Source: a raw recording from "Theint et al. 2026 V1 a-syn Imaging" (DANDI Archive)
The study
Lewy body dementias involve alpha-synuclein aggregates in cortical neurons and impaired visual perception. Thy1-jRGECO1a mice were injected in primary visual cortex (V1) with alpha-synuclein pre-formed fibrils, which seed aggregates, or a control solution, then imaged awake through a cranial window over the following months.

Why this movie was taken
It is one of many recordings of spontaneous and visually evoked activity, not chosen for what it shows, and may be uneventful. Here the awake, head-fixed mouse faces a black screen, 5 months after injection; the file does not say which injection. Two-photon imaging, upper layers of V1, 200 µm deep. jRGECO1a is a red calcium indicator that brightens in neurons and their processes when they fire; aggregates are not reported. Left: fluorescence. Right: rise above each pixel's 30th percentile in this clip (dF/F, black 0%, white +60%), smoothed, dim pixels damped; faint flickering grain is photon noise. The clip is 59.6 s of a longer recording, 150 frames, each averaging 4 raw frames (10 Hz raw, about 0.4 s per frame). Pixels 1.1 µm. Frames were rigidly aligned; depth motion and bleaching are uncorrected. Contrast is fixed; orientation may be rotated or mirrored.

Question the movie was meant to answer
What spontaneous neuronal activity is present in this V1 field, and, across the collection, does it differ with alpha-synuclein pathology?

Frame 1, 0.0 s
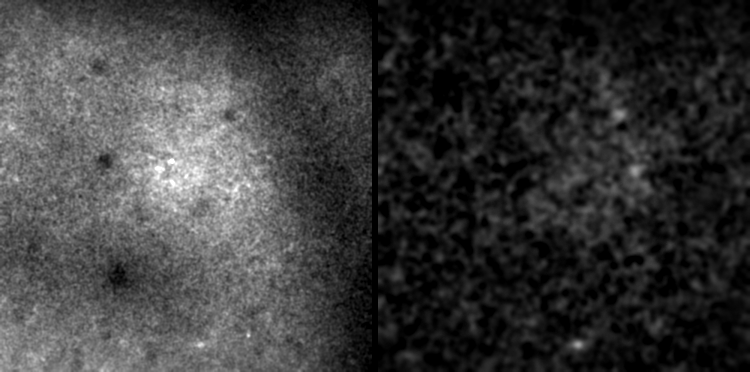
The field holds the upper-layer circuit of mouse V1, probably layer 2/3, where excitatory pyramidal neurons exchange local input with one another and are held in check by inhibitory interneurons. When a jRGECO1a-expressing neuron fires, calcium enters through voltage-gated channels and the indicator brightens within tens of milliseconds, then fades over some hundreds of milliseconds, so each 0.4 s frame reports recent spiking, not single spikes. Much of the baseline glow comes from neuropil, the dense mesh of dendrites and axons between cell bodies. The compact dark spots are probably penetrating vessels or unlabelled cells, and the broad dim flank probably lies under a surface vessel. With only a black screen, firing should reflect internal drive and arousal. In other work, alpha-synuclein seeds cause aggregates that disturb synapses and excitability, but this animal's injection is unknown.

At the start the network is mostly quiet. Three small sites, roughly soma-sized, stand above baseline: two beside the bright neuropil patch and one near the field's edge, where raw fluorescence is also bright. They are probably individual active neurons or dendrites. The patch itself is faintly raised, which could be weak shared neuropil activity or a small depth shift; later frames must separate these.

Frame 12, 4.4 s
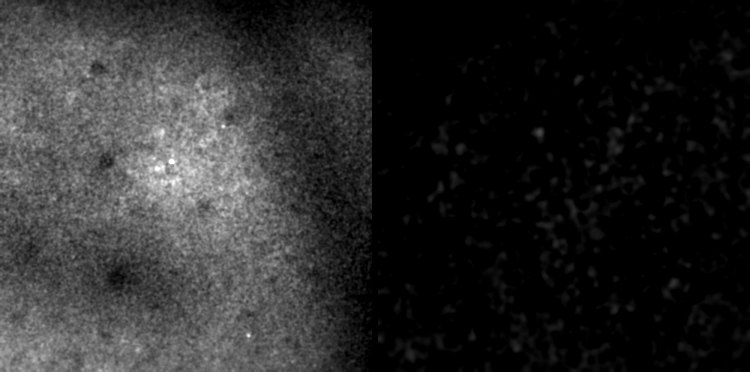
A few neurons fire in brief, sparse episodes, then the local circuit falls quiet again. The three sites active at the start have faded by 0.8 s, when a few others are weakly raised. The clearest events come from one compact structure in the bright neuropil patch, probably a soma or a dendrite crossing the plane. It brightens once at 1.2 s, is back near baseline at 1.6 s, then rises again, more strongly, at 2.4 and 2.8 s and is gone by 3.6 s. Each rise is centred on the same spot and shows in raw fluorescence, so it probably reports two short spike bursts in one cell. Fainter neighbours rise with the second burst, and another site near the field's edge brightens at 2.8 s; this could be shared input, though one episode cannot show coupling.

The diffuse signal also rises across the field at 2.8 s and is low at 1.6 and 4.4 s. Arousal-linked neuropil input could do this, but depth motion could too. The patch's initial rise was therefore transient, its cause still unresolved.

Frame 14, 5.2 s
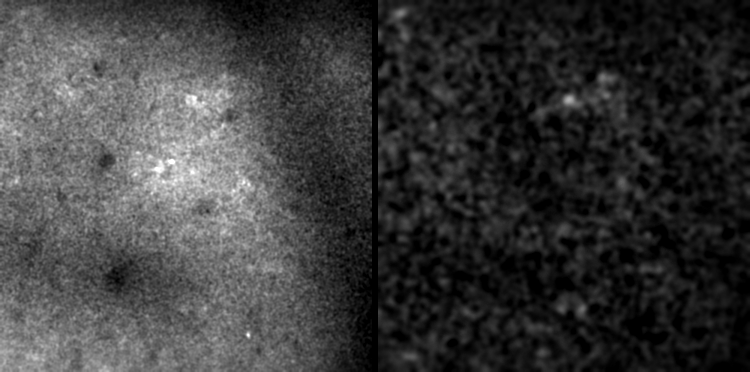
Another small group of neurons or dendrites probably becomes active as the quiet spell ends. At 5.2 s jRGECO1a brightens at a compact site on the upper side of the bright neuropil patch, with a weaker site beside it, and the raw fluorescence brightens there too. The rise is confined to a small spot and was absent at 4.8 s, as expected if calcium entered during a short spike burst. A faint streak leading off the brighter site could be a dendrite. Fainter spots near a far corner and on the opposite side of the field are less certain.

The diffuse signal climbs too, in steps from 4.4 to 5.2 s. Shared neuropil input is possible, but depth motion now looks more likely to contribute: a bright punctum beside a dark spot disappears, while fine structures along the patch's flank sharpen with little dF/F rise. Motion could also have brought the active site into focus, so it needs to persist and decay in place to count as firing.

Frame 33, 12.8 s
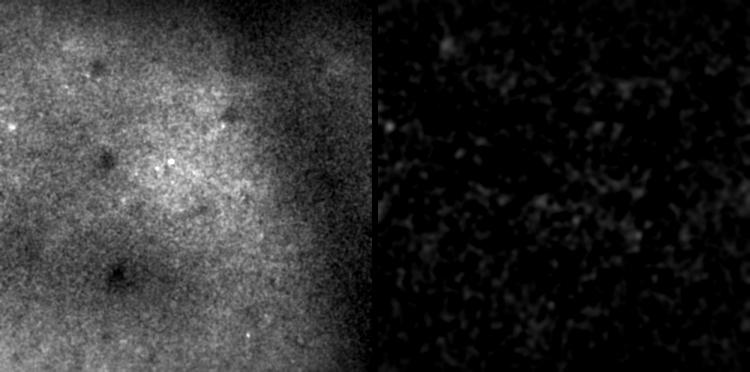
The circuit stays sparse, with no population-wide burst, but one neuron or dendrite in the neuropil patch fires hard. The cells or processes active on the patch's upper side are back near baseline by 6.4 s and do not visibly re-engage. That fits a short spike burst followed by calcium clearance, but a brief shift in focus could look the same.

One of the paired bright puncta jumps at 9.2 s to about 55% above baseline, holds there through 10.0 s and is back to baseline by 10.8 s. Its partner, about 16 µm away, stays flat. Refocusing should not raise one and spare the other, so jRGECO1a probably reports about a second of sustained spiking, at the spot that fired at 1.2 and 2.4 s. A small site near the dim flank brightens at 11.2 s, in raw fluorescence too, and fades by 12.8 s, probably a separate brief event. At 12.8 s a punctum at the field's edge is bright but shows little dF/F, so firing is uncertain.

The punctum beside the dark spot comes and goes, so some depth motion is likely. The diffuse signal falls, then rises weakly at 8.0 and 11.2 s without tracking that punctum consistently.

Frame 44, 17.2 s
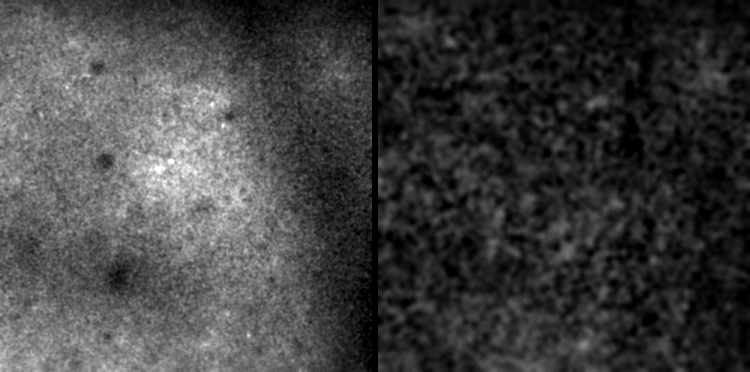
The V1 network stays sparse until 16.4 s, when its diffuse signal is lowest in this stretch, and then the whole field brightens together by 17.2 s. The rise is weak, to about 7% above baseline, but broad, reaching beyond the bright patch to the dim flank and far corner, so it probably reflects neuropil rather than a few cell bodies. A shared volley of synaptic input, for instance with a change in arousal, could load many dendrites and axons with calcium this fast. Depth motion remains a rival: a new punctum appears on the upper side of the patch. Whether the glow decays over the next second or so will help separate them.

Before this, individual sites brighten only briefly. The site near the dim flank is raised again from 13.2 to 14.0 s. The same one of the paired puncta rises by about a quarter at 14.8 s, while its partner does not, probably a weak burst. The clearest event is at 16.0 s, when a site near the lower edge brightens in raw fluorescence too and leaves a residue in place at 16.4 s, against the falling background. These are probably small spike bursts in separate neurons or processes.

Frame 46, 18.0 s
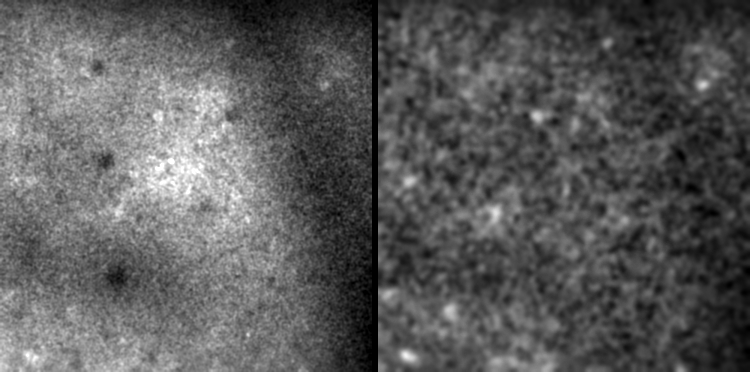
The V1 field now brightens much more strongly, probably in a brief population-wide surge of neuropil calcium. Diffuse jRGECO1a holds its level at 17.6 s instead of decaying, then doubles by 18.0 s to about 17% above baseline, some six times its usual value, in the patch, the far corner and the dim flank alike. The fine resting structure of the field loses no contrast: the steady partner in the patch stays in place, and the pair simply stands out less against brighter neuropil. A large depth shift is therefore unlikely to be the cause, though one tiny fixed punctum dims, so a small displacement may contribute. In other work, neuropil fluctuations in mouse V1 are coherent over at least 200 µm [PMC5519560], as a shared volley of input would produce.

The best candidates for local firing are two sites, one below the patch and one beyond the dim flank in the far corner, which rise at 17.6 s and climb further at 18.0 s. Others, on the patch's upper side and near the opposite edge and corner, appear only with the surge. Movement or arousal of the mouse could drive neurons and neuropil together, but behaviour is not shown.

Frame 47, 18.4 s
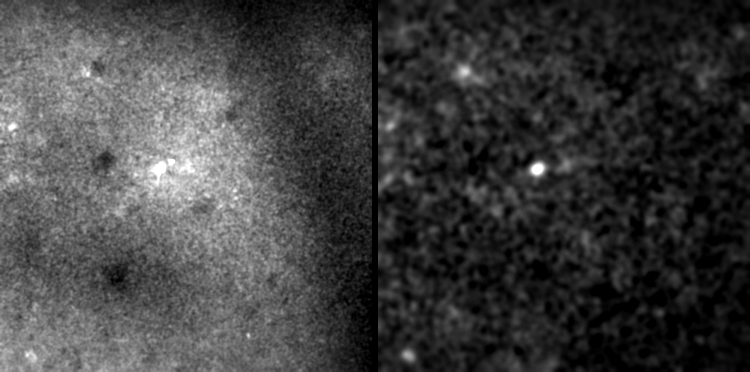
The population-wide surge subsides, and one neuron or dendrite in the neuropil patch now probably fires strongly. The diffuse jRGECO1a signal drops from about 17% to 7% within 0.4 s. Such a fast fall suits this indicator, whose half-decay in V1 of Thy1-jRGECO1a mice was 110–180 ms under anaesthesia [PMC6181368], so no return of the imaging plane is needed to explain it. The punctum beside the dark spot and the one at the field's edge do sharpen, so a small movement may be superimposed.

Only one of the paired puncta gains a large signal, reaching the top of the 60% scale, while its partner stays nearly flat. Refocusing should not favour one structure so strongly, so a spike burst is probable. The site beside the dark spot also rises, to nearly 50%, with a faint process-like streak, and the edge punctum to about 35%.

A corner site stays raised after the surge has fallen, which strengthens its case for firing. The two earlier candidates, below the patch and beyond the dim flank, mostly fade with the surge; brief bursts that ended with it would look like this.

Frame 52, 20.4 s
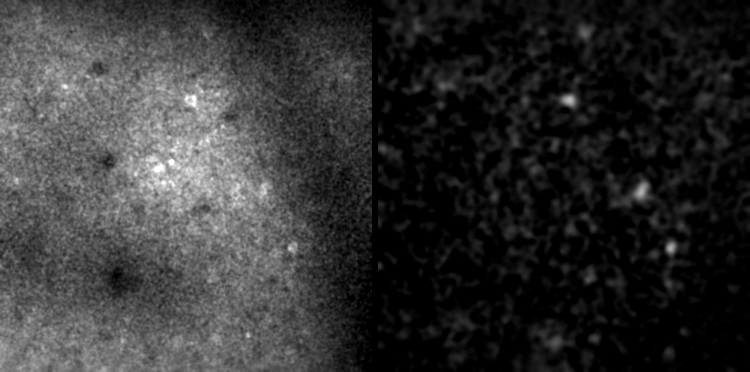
The neuron or dendrite in the neuropil patch tapers off its burst while activity appears at other sites. Its jRGECO1a signal is still at the top of the scale at 18.8 s, falls to about 40% at 19.2 and 19.6 s and 29% at 20.0 s, and is nearly gone by 20.4 s. Its paired partner stays in view without a matching rise. A fall this long outlasts the indicator's own decay, so spiking probably continued at a declining rate.

As it fades, the diffuse signal rises again across the field at 19.6 s, to about half its earlier peak, and is low by 20.4 s, possibly a second, weaker wave of neuropil input. A ring-like structure on the dim flank brightens for that frame only. At 20.0 s two other sites appear, one on the patch's upper side and one about 20 µm from the ring; both persist at 20.4 s, when a third rises farther along the flank. The upper site looks faintly ring-like, perhaps a soma with indicator excluded from its nucleus. These are probably separate neurons, though the order does not show that one drives another.

Some refocusing remains possible, since small puncta come and go. The corner site is gone by 18.8 s; the flickers that follow nearby lie tens of micrometres away, so they are probably other cells.

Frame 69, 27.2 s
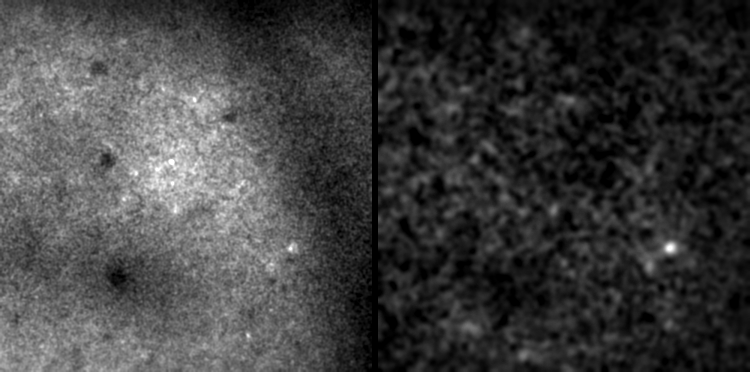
One neuron or dendrite along the dim flank probably fires again. jRGECO1a rises at 26.8 s at the same spot that was active at 20.4 s, now more strongly, and is equally high at 27.2 s. Recurrence in place makes a real active cell or process more likely, although a repeated return to the same depth could also bring it into view. A weaker spot beside it may be a neighbour or part of the same cell.

The other two sites active at 20.4 s also clear by 21.6 s. Near the lower edge, a separate site fires for about a second, from 21.2 to 22.0 s, at the spot that was active at 16.0 s. The circuit is nearly silent only at 22.4 s. Afterwards single sites flicker: one on the flank at 23.6 s, close to the spot active at 20.0–20.4 s, one far from it at 24.4 s, and two in the lower field at 25.2 s. At 26.0 s several scattered sites brighten together, including two on the patch's upper side and two toward the lower flank, then mostly fade by 27.2 s. Shared input could recruit them, but small puncta also come and go, so some refocusing probably contributes.

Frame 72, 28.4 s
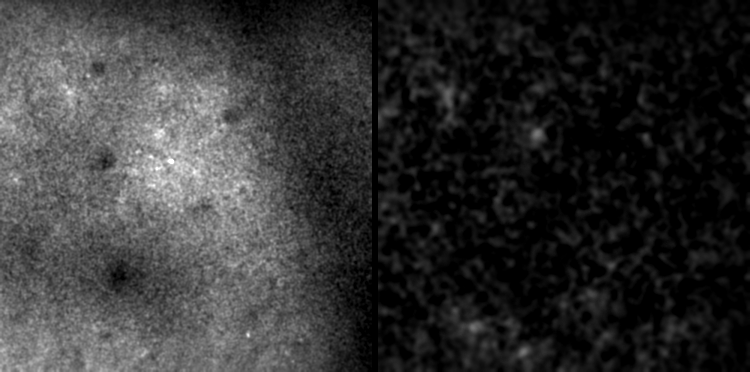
The flank neuron or dendrite probably ends its burst and clears calcium. Its jRGECO1a signal falls in steps from 27.2 through 27.6 and 28.0 s and is gone by 28.4 s, always at the same spot. In Thy1-jRGECO1a V1 the indicator's half-decay was 110–180 ms under anaesthesia [PMC6181368], so a fade over about a second suggests spiking that tailed off rather than one volley left to decay. Together with the recurrence, it fits firing better than an abrupt focus change. The weak spot beside it is already gone at 27.6 s, so the two do not follow the same time course.

Other sites take over briefly. At 28.0 s, one on the neuropil patch's upper side and another between the flank and the lower field rise together. The first lingers at 28.4 s; the second is gone, so it is a weaker candidate for firing. A dim site near the lower edge stays slightly raised throughout, perhaps from low-rate activity.

The diffuse signal falls to a low level by 28.4 s, so neuropil drive appears weak. Depth still wavers: the punctum beside the dark spot reappears only at 27.6 s.

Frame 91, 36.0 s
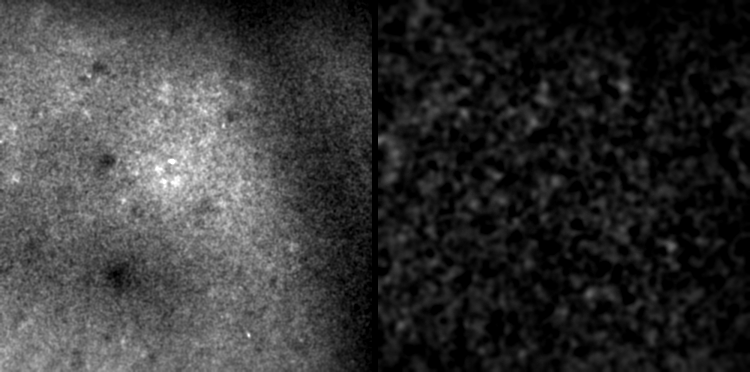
V1 activity continues as brief bursts in a few cells or processes, then returns to near silence. Between the dim flank and the lower field, one compact site brightens at 29.2 s and peaks at 29.6 s, when a second beside it joins; both show strong jRGECO1a signals, clear in raw fluorescence. Both leave faint residues in place at 30.8 s, even as the diffuse signal reaches its low for this stretch. That fits two neurons or dendrites spiking, then clearing calcium. Later each fires without the other, the second at 34.0–34.4 s and the first at 35.6 s, so they are probably separate cells that share input only at times.

By 32.0 s, activity appears on the neuropil patch's upper side and toward the nearby corner, where a fine streak may be a dendrite. The upper site is quiet at 33.6 s, fires again more strongly at 34.8 s, and is quiet by 36.0 s, which favours real bursts over refocusing. At 34.0 s the same one of the paired puncta rises modestly without its partner. Structures within the patch sharpen at 33.6 and 36.0 s with little dF/F, so some depth motion probably persists. At 36.0 s only weak, scattered signal remains, with no clear burst.

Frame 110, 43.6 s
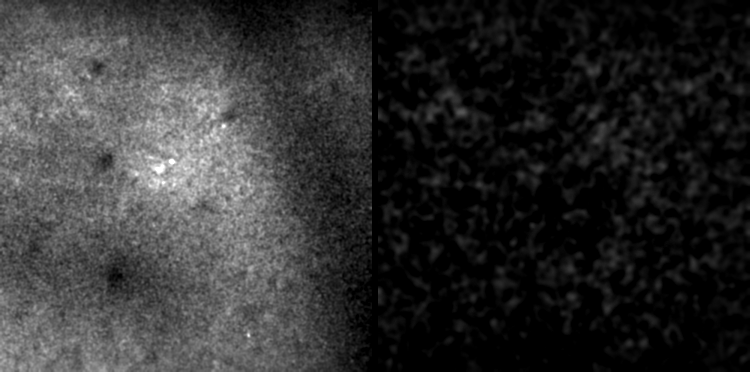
The V1 circuit still works in brief, sparse bursts, and one structure in the neuropil patch probably spikes hard twice. At 38.4 s one of the paired puncta shows a compact, strong jRGECO1a rise while its partner barely changes, and it is at baseline by 40.0 s with both still visible. At 42.8 s the same spot jumps again, to nearly the top of the 60% scale, is still raised at 43.2 s and has faded by 43.6 s. Calcium entry and clearance fit better than defocus. The position matches the burst at 18.4 s, so one cell or dendrite is probably firing repeatedly, independently of its partner.

Weaker sites recur too. Two on the patch's upper side rise together at 36.4 s and again at 41.2 s. One near the dark spot, beyond the patch, is raised at 37.2–37.6 and again at 42.4–42.8 s, and the flank site returns at 40.0 s and peaks at 40.4 s.

The diffuse signal bottoms at 41.6 s, rises broadly at 42.4 and 42.8 s and mostly subsides by 43.6 s. Shared neuropil input is possible, since the strongest burst rides on this rise, but small puncta also come and go, so depth drift persists.

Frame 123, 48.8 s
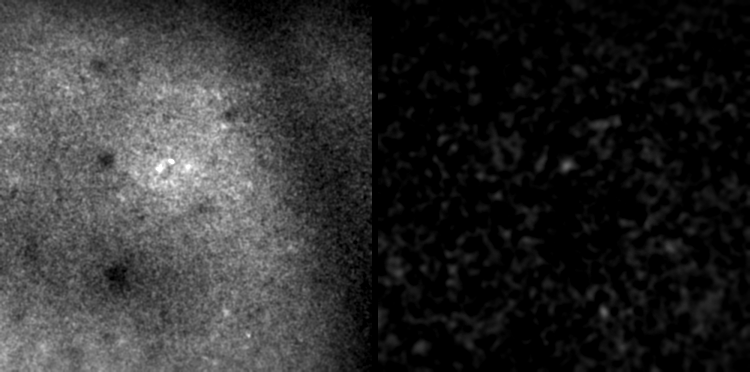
Firing passes among single structures again after the circuit falls nearly silent at 45.2 s. The same one of the paired puncta in the neuropil patch is slightly raised at 46.0 and 46.4 s, peaks at 46.8 s, is lower at 47.2 s and back near baseline by 47.6 s. Its partner stays in view without a comparable rise, so a short spike burst followed by calcium clearance is likely, as in the earlier episodes of one-sided activity in this pair.

After it fades, a neuron or dendrite on the patch's flank side brightens sharply at 48.0 s and is gone by 48.8 s, when another rises right beside the pair. These single-frame events are weaker evidence. A lower-field site faint at 48.0 s strengthens by 48.8 s, more consistent with ongoing calcium entry. The sequence does not show that one cell drives the next.

The diffuse signal swells at 47.2 s and subsides by 48.8 s, perhaps from shared neuropil input. Depth motion may contribute, since new puncta appear at 47.2 s while the one flanking the patch dims.

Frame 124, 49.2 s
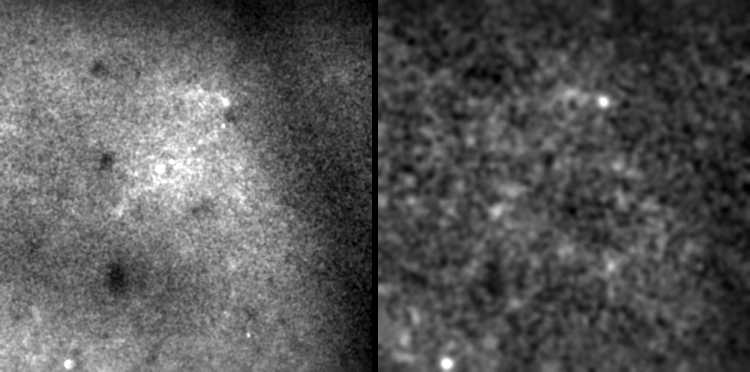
The V1 field brightens nearly everywhere within 0.4 s, probably as a population-wide surge of neuropil calcium like the one at 18.0 s. Diffuse jRGECO1a rises from about 1.5% to 15% above baseline. The resting fine structure keeps its contrast: the tiny punctum in the lower field and the one beside the patch-edge dark spot are as sharp as before, and the paired puncta only merge into the brighter neuropil around them. That argues against a shift of the imaging plane as the main cause. A volley of shared input could do this, perhaps with movement or arousal of the mouse, but behaviour is not shown.

Two compact sites stand far above the diffuse rise, one beside the dark spot at the patch's edge and one at the field's lower edge, both near 60% and bright in raw fluorescence. They are probably somata or dendrites filling with calcium during spiking; persistence in place would support that. Weaker sites rise with them, including one on the patch's lower flank that was also active at 17.6–18.0 s, and fine process-like streaks around the patch may be dendrites.

The lower-field site that was strengthening at 48.8 s and the spot beside the pair no longer stand out, perhaps only because their surroundings are brighter.

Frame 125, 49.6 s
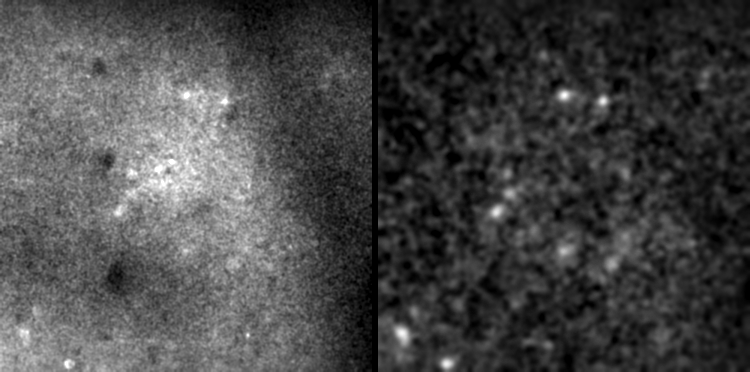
Several neurons or dendrites remain active while the V1 field-wide glow eases. The diffuse signal falls by about a third within 0.4 s but stays near 10%, more than three times its usual level, even though the paired puncta stand apart clearly and the resting structure is sharp. A sharp field that still glows points to continuing neuropil calcium rather than a brief excursion of the imaging plane.

The two compact sites, beside the dark spot and at the lower edge, stay raised in place though somewhat dimmer, which strengthens the case for spiking; the lower one looks faintly ring-like, perhaps a soma with indicator excluded from its nucleus.

Signal also grows against the falling background at a site on the patch's lower flank and another near the lower corner, both already raised, suggesting continuing calcium entry. A compact site on the patch's upper side, raised a little at 49.2 s, is now as strong as they are. About six sites are clearly active at once. Their overlap could reflect shared, perhaps arousal-linked, input, but cannot show coupling.

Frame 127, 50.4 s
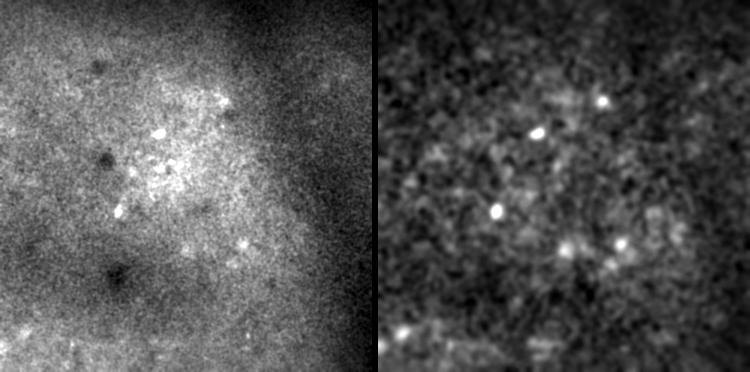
V1 activity continues as an overlapping run of local bursts within a sustained rise of neuropil calcium. The diffuse signal eases slightly at 50.0 s, then climbs again to about 14% at 50.4 s, nearly its level at 49.2 s. Seven compact sites stand above it, with different neurons or dendrites peaking in turn, so this is the busiest state the circuit has yet reached.

The strongest new event starts abruptly at 50.0 s, beside the dim flank, and is still in place at 50.4 s, consistent with continued spiking. A second site, in the upper part of the neuropil patch, is modest at 50.0 s and intense by 50.4 s, while the paired puncta nearby stay visible without a matching rise; calcium entry is therefore more likely than refocusing. The site near the lower corner stays strong throughout.

The patch's lower-flank site and the one beside the dark spot both dip at 50.0 s and recover at 50.4 s, in step with the diffuse signal. Renewed spiking under shared drive would do this; a brief movement is possible, but the resting structure stays sharp. The lower-edge structure instead falls stepwise toward the level of its surroundings, which suggests its first burst is ending.

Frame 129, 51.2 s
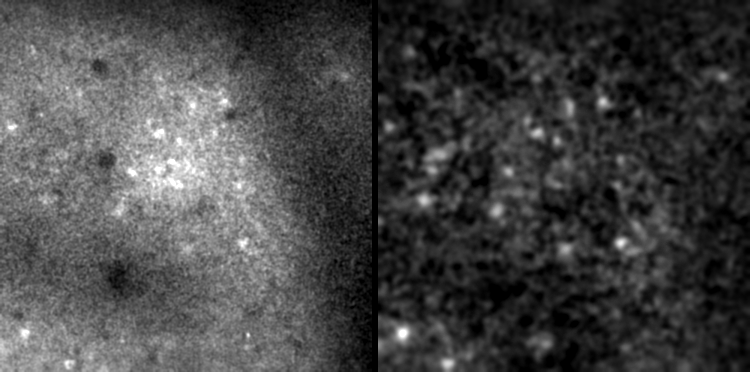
The V1 neurons or dendrites that were most active begin to wind down, but the circuit as a whole is still in its most active state. The sites in the upper part of the neuropil patch and on its lower flank fall in steps, from the top of the scale to about 50% at 50.8 s and 40% at 51.2 s, fading in place. That is slower than the indicator alone would decay, so spiking probably continues at a falling rate. At 50.8 s the fine resting structure is slightly blurred, so defocus may add to the first drop.

The site beside the dim flank stays raised, perhaps from continued firing, and the one near the lower corner remains strong throughout. The lower-edge site, faint at 50.8 s, strengthens by 51.2 s at exactly the spot that fired at 49.2 s, probably a second burst in the same cell. Several further spots appear across the field, bringing the number of clearly active sites to nine, the most so far; some may be structures coming into focus. The diffuse signal falls gradually to about 9%, still three times its usual level, so neuropil drive is easing rather than absent.

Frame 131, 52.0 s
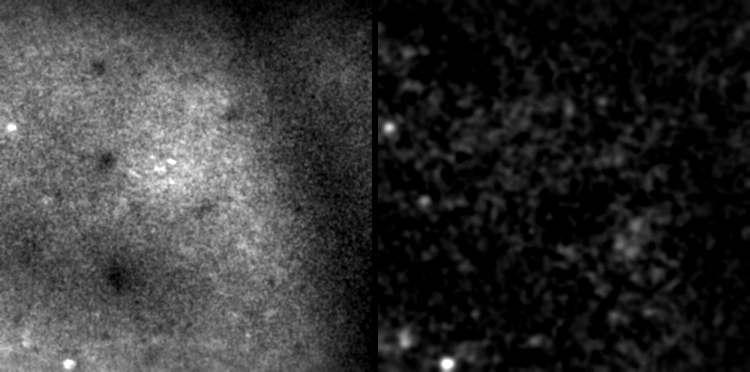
One neuron or dendrite at the field's lower edge keeps loading calcium while the long surge of V1 activity ends. Its jRGECO1a signal grows in place from 51.2 through 51.6 to 52.0 s, even as the diffuse signal drops from about 9% to 3%. That supports its second burst, and repeated spiking is more likely than a single focus change.

The other sites end less cleanly. The one near the lower corner falls in steps, to about 40% at 51.6 s and less at 52.0 s, consistent with waning spiking and calcium clearance. Those beside the dark spot and beside the dim flank hold through 51.6 s; at 52.0 s the first is nearly gone and the second is a diffuse smudge. In that same step the puncta on the neuropil patch's upper side vanish, the central puncta look streaked and the resting fine structure loses about a tenth of its contrast, so the plane has probably moved, and these losses cannot all be read as silence. The edge punctum brightens sharply at 52.0 s, with a clear dF/F rise, but refocusing could explain that as well as firing.

